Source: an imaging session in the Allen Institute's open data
# Neurons near the surface of motor cortex that suppress their neighbours

Make one neuron in this patch of mouse motor cortex fire, and the labelled cells around it grow quieter. Of 90 cells driven one at a time with light, 85 lowered the average activity of their near neighbours. The effect was at half strength about 110 µm away and gone a little beyond 200 µm. The records do not name the cell type, but this is how a network of inhibitory interneurons should behave.

The same cells were watched while the mouse earned water with the activity of one of them, and there the strong local suppression was nowhere to be seen. Close neighbours were no less alike than distant cells. Their activity followed licking, the start of each trial and slow changes that spanned the whole field. The cell that earned the water showed no sign of learning. It was already active most of the time, and the mouse failed mainly when that cell sank into long lulls.

## The cells and the experiment

Most cortical neurons are excitatory. A minority, the interneurons, release the inhibitory transmitter GABA onto nearby cells, including other interneurons. Inhibition of inhibition decides which of the circuit's brakes is applied at a given moment. Much of what is known about it comes from brain slices, which cannot show how much one cell matters in an awake animal.

This male mouse, eight and a half months old, carried the Ai230 transgene. It gives a cell both a calcium indicator, XCaMP-G, which brightens when the cell fires, and a light-gated channel, ChRmine, which lets a laser make it fire. The transgene must be switched on by the enzyme Cre, and the records do not say which cells received it. The labelled cells were sparse. The imaged plane, 0.83 mm square and 120 µm deep in primary motor cortex, lay at about the border of layers 1 and 2 and gave 223 usable cells besides the one that controlled the task. Changes below are percentages of a cell's average brightness.

For 20 minutes, brief laser pulses 0.6 seconds apart drove 90 cells singly and in random order, about 21 times each. The same 90 served as one another's neighbours. Then came four and a half minutes of rest, 26 minutes of the task and a repeat of the stimulation.

The task was a brain–computer interface. After a start tone, a water spout moved towards the mouse whenever one chosen neuron, the conditioned cell, was brighter than a threshold. Bringing the spout in within ten seconds counted as a hit, and a lick then released water. The mouse scored 90 hits in 128 trials. All measurements here come from this one session, and results from other work are marked as such.

## 1. One cell suppresses its neighbours out to about 200 µm

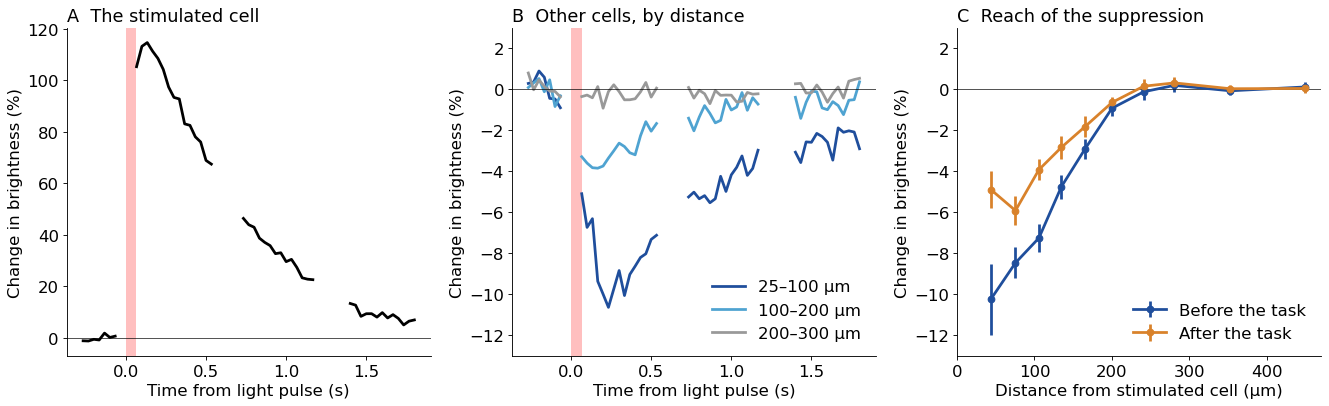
A pulse clearly activated 87 of the 90 targets and typically doubled their brightness (panel A; the gaps hide flashes from the laser). Cells 25–100 µm away dimmed by 8.9% on average over the next 0.4 seconds. The drop was 5.5% at 100–150 µm, about 2% at 150–200 µm and half a percent or less at 200–300 µm (panels B and C). It was visible about 70 ms after the pulse began, was deepest at about 0.23 seconds, and had half recovered by about 0.9 seconds. The indicator is slow, so the inhibition itself may be much briefer.

Suppression was close to the rule. Among 356 pairings of a target with a neighbour 25–100 µm away, 87% went downwards. In 38% the drop stood clear of pulse-to-pulse noise, whereas 0.3% showed a clear rise. For distant pairings, each direction passed the same test 3% of the time, about what chance gives. Assigning the targets to the wrong places left a drop of only 1%.

The dimming behaved like lost firing. A given cell lost 12.5% when it had been highly active just before the pulse and 5.1% when it had been quiet. Bright cells also lost more light than dim ones, which a darkening of the background glow would not produce. That a drop shows at all implies that these cells fire steadily enough to have something to lose.

Other work gives a useful contrast. Driving one excitatory neuron in auditory or parietal cortex excites its closest neighbours and suppresses a diffuse surround (Journal of Neuroscience, 2025, PMC11905346). Here there was no such excitatory centre, and suppression was strongest close in. The simplest mechanism is that the targets release GABA onto the cells within reach of their axons. An indirect route through unlabelled cells is not excluded.

Against the simple reading, suppression depended little on how much the target brightened. The least responsive third of targets brightened by 65% and dimmed their neighbours by 8%, against about 150% and 11% for the most responsive third. In the second round, a few barely brightened and still suppressed. Brightness may be a poor gauge of spikes, or the laser may also excite other cells' fibres passing through its spot.

## 2. The pattern of suppression outlasts the task

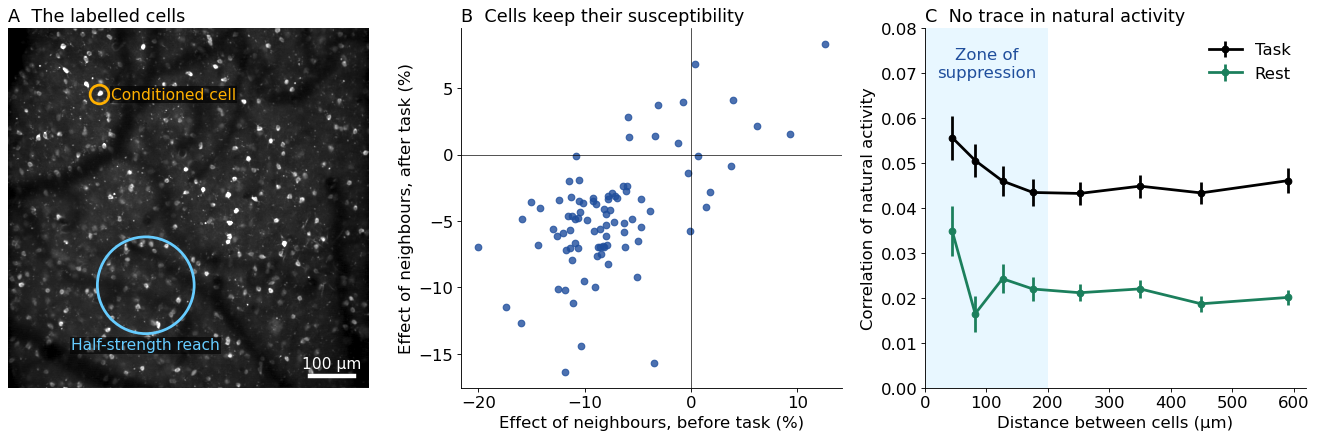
Each cell sits within the reach of many others (panel A): the typical cell had nine recorded neighbours within 100 µm in this plane alone. They were not equally affected. Cells that were strongly suppressed before the task were again strongly suppressed about an hour later (panel B; rank correlation 0.51). The third of cells that were most susceptible in the first round dimmed by 6.3% in the second, and the least susceptible third by only about 2%. The resistant minority could be a different cell type. They tended to be dimmer, but brightness did not account for the repeatability.

A cell's strength as a suppressor was about as repeatable (correlation 0.4). The strongest third in the first round dimmed their neighbours by 6.9% in the second, and the weakest third by 3.6%. Particular pairings also kept a small bias of their own (correlation 0.2). The size of the effect probably depends on both ends, the sender's axon and the receiver's receptors or firing level. It seemed blind to function, however. Once distance was allowed for, it was unrelated to how similarly two cells behaved in the task (correlation −0.05).

After the task, suppression between the same near pairs had shrunk from 8.9% to 5.5%, while its reach hardly changed. This should not be read as learning. The targets' own responses shrank in almost the same proportion, by 36% against 39%, and had begun to fade during the first round, before any trial. The stimulus was probably losing its power to make cells fire. Because the laser setting was unchanged, the parallel decline also argues against a direct effect of light or heat.

## 3. Natural activity hides the suppression

Cells that inhibit each other might be expected to take turns. They did not (panel C above). During the task, the activity of cells 25–100 µm apart had an average correlation of 0.052, against 0.046 for cells more than 300 µm apart. At rest the values were about 0.03 and 0.02. Measurement noise makes all these numbers small, but the comparison is fair. Neighbours were, if anything, slightly more alike, and no dip appeared on timescales under two seconds either.

Pairs did have lasting relationships. Those that varied together at rest tended to do so in the task (correlation across pairs 0.50). Position had very little to do with which pairs these were.

One possible explanation is that neighbours share excitatory input, which pulls them together about as much as their inhibition pushes them apart. The laser would break that balance by driving one cell alone, and perhaps harder than it usually fires. Whatever the cause, passive observation of these cells would have missed the clearest interaction between them.

## 4. Misses come when the conditioned cell and its partners fall quiet

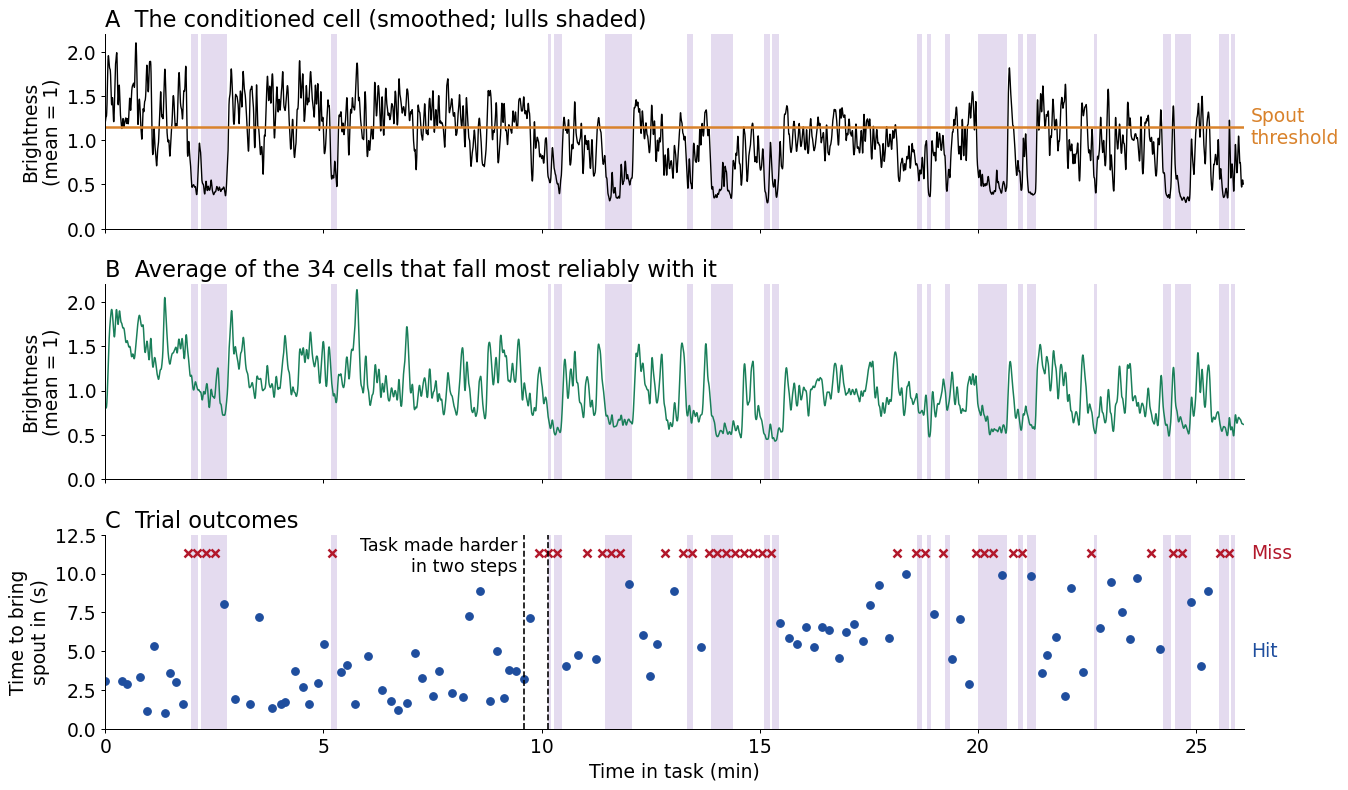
The conditioned cell held a high, fluctuating level for minutes at a time, interrupted by 21 lulls of 5 to 40 seconds (panel A; smoothing hides brief peaks that also moved the spout). In a lull its brightness fell to about 43% of its level at other times. Lulls filled 19% of the task, and 18 of them came after the task was made harder, when the cell was dimmer overall.

Only 5 of the 21 trials that began in a lull were hits, against 85 of the other 107 (panel C). A quiet cell cannot move the spout, so part of this is built into the task. The informative part is that the cell's condition carried over between trials. When it had been low in the two seconds before a trial, 35% of trials were hits, against 79% otherwise. A miss followed a miss 57% of the time, but followed a hit only 19% of the time (31% once the task was harder).

The cell did not fall quiet alone. Comparing only moments without licking, at least 34 other cells dropped during the lulls, typically by 17%, and only a handful rose (panel B). The drop was nearly as deep with moments of brain movement also left out, though few cells then showed it clearly on their own. The partners were spread across the field, typically about 400 µm from the conditioned cell, nearly as far as cells in general. They were not recruited by this day's training, since each cell's coupling to the conditioned cell at rest predicted its coupling in the task (correlation 0.75).

A signal this slow and widespread probably arrives from outside the local circuit. Arousal, carried by acetylcholine or noradrenaline, is a natural guess, and body movement is another. Neither pupil nor limb measurements were available to decide. The signal was also far from commanding the whole population. The other cells' activity before the tone ranked a coming hit above a coming miss 68% of the time, no better than knowing the previous trial's outcome.

## 5. The conditioned cell did not learn to fire more

In published experiments with this task, conditioned cells in excitatory populations moved the spout with brief bursts, and their responses roughly doubled within 40 trials as hit rates rose (Daie and colleagues, 2026 preprint, PMC12991118). Nothing like that happened here. The first ten trials were all hits, leaving little room to improve, and the cell's activity during trials showed no trend over the first 40.

Little was being asked of it. The threshold lay near the cell's median resting brightness, as in the published task, so the cell exceeded it 40% of the time at rest, against 53% early in the task. In 88% of ten-second stretches of rest, it produced as much drive as a typical early hit required. It was also more active after success than while earning it. About a second after the reward it was 15% brighter than during the spout's approach, and the difference went that way on 78% of hits.

At trials 49 and 52 the task was made harder, cutting the spout's speed by a quarter to a third for the same activity. The cell did not compensate. Its time above threshold fell to 26%, hits fell from 89% to 59%, and the median time to bring the spout in doubled from 3 to 6 seconds. The setting alone does not explain the misses, since the cell's earlier activity would still have earned about 90% hits under it.

How much its firing really declined is uncertain. The cell dimmed by 28% while the typical cell dimmed by about a tenth, but its floor during lulls also sank by about a fifth, and the focus appears to have drifted in mid-session. Fading, drift and waning thirst could all contribute. The safe conclusion is that no increase was detectable. Perhaps a steadily active cell offers a poor teaching signal, because reward arrives without any distinct event to reinforce. One cell on one day cannot show that such cells are untrainable.

## 6. Licking divides the population as the movement begins

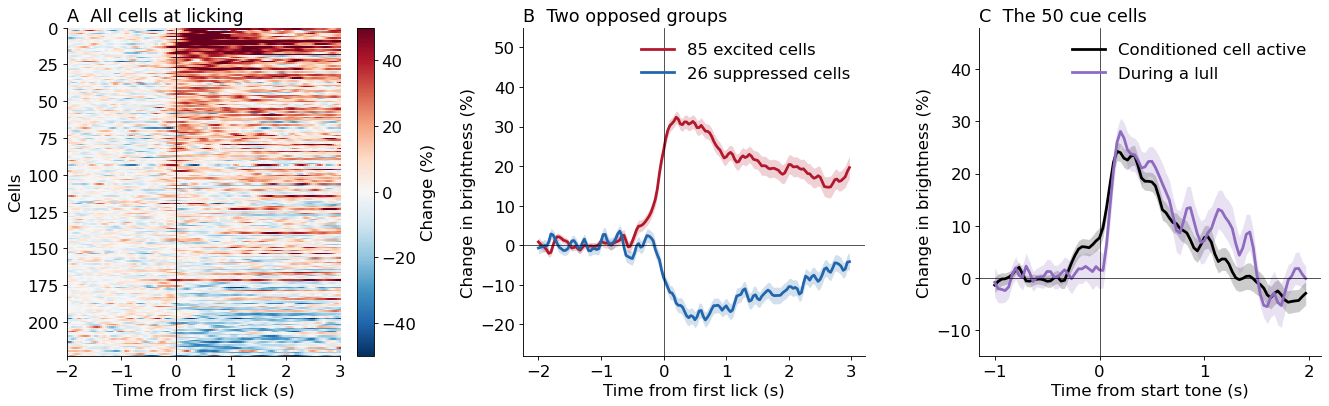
Half the cells changed at the start of the 122 bouts of licking, which registered only when the tongue touched the spout. In the first second, 85 cells (38%) brightened, typically by 22%, and 26 (12%) dimmed, typically by 15% (panels A and B). A cell's response on half the bouts predicted its response on the other half well (correlation 0.88). Water was not the whole cause. Bouts whose first lick brought none produced a similar pattern across cells (correlation 0.77), though a weaker one.

There was little advance warning. The excited group reached a fifth of its peak about 0.27 seconds before contact, and half its peak less than 0.1 seconds before. On rewarded bouts the rise began only about 0.1 seconds ahead, when the mouth was probably already moving. Just five cells individually showed a reliable rise between 0.4 and 0.1 seconds before contact. These cells accompany the act, and show no long preparatory build-up.

Licking shifted the brain by 1–2 µm, which can mimic activity. But that shift had largely ended within a second, whereas both groups still held about 60% of their response two seconds on.

The suppressed group reached half its depth about 0.1 seconds after the excited group reached half its height. That order would fit the excited cells inhibiting the others, but the indicator fades more slowly than it brightens and could produce the lag by itself. Nor does the geography support so simple a story. Suppressed cells had 3.3 lick-excited neighbours within 100 µm, and other cells had 3.4. Which way a cell goes probably depends more on its own inputs than on who surrounds it.

## 7. The start signal gets through even in a lull

Fifty cells (22%) brightened at the start of a trial, and only four dimmed. The response reached half its height about 0.1 seconds after the tone, peaked near 0.2 seconds and had halved again by about 0.6 seconds (panel C above). Twenty-six of the 50 were also excited by licking.

This response was indifferent to what came next. It averaged 22% on hits and 21% on misses. It was 23% when the trial began in a lull and 21% otherwise. So in a run of failures, word that a trial had begun was still reaching motor cortex at full strength. What was missing was the sustained activity of the conditioned cell.

The response need not be auditory. After a hit, about 40% of the rise came before the tone, while the spout was withdrawing, and the tone itself coincided with a faint light and a brief jolt of the image. It may be a general alerting or startle signal. Its independence from the lulls hints that the fast and slow signals arrive by different routes.

## What kind of circuit is this?

The session shows a sparse population of superficial cells that suppress one another over about 200 µm, while following signals spread over at least 800 µm. That they are inhibitory is a strong inference, and their subtype is a guess. Slice work in visual cortex finds that parvalbumin interneurons commonly inhibit one another and somatostatin interneurons rarely do, though this varies by region (eNeuro, 2022, PMC8856710). Layer 1 holds other interneurons, marked by the gene Ndnf, that give prolonged inhibition to the dendrites of pyramidal cells (Abs and colleagues, 2018, PMC6226614). The shallow depth and the widespread suppression would fit such cells, or a mixture of classes. They fit a pure somatostatin population less well.

If the cells are interneurons, their mutual suppression could act as a local limit. When licking or a change of state drives many of them together, each would restrain the rest, keeping the total inhibition in a small patch of cortex within bounds. Testing that idea would mean watching the excitatory cells, which were presumably among the unlabelled majority here.

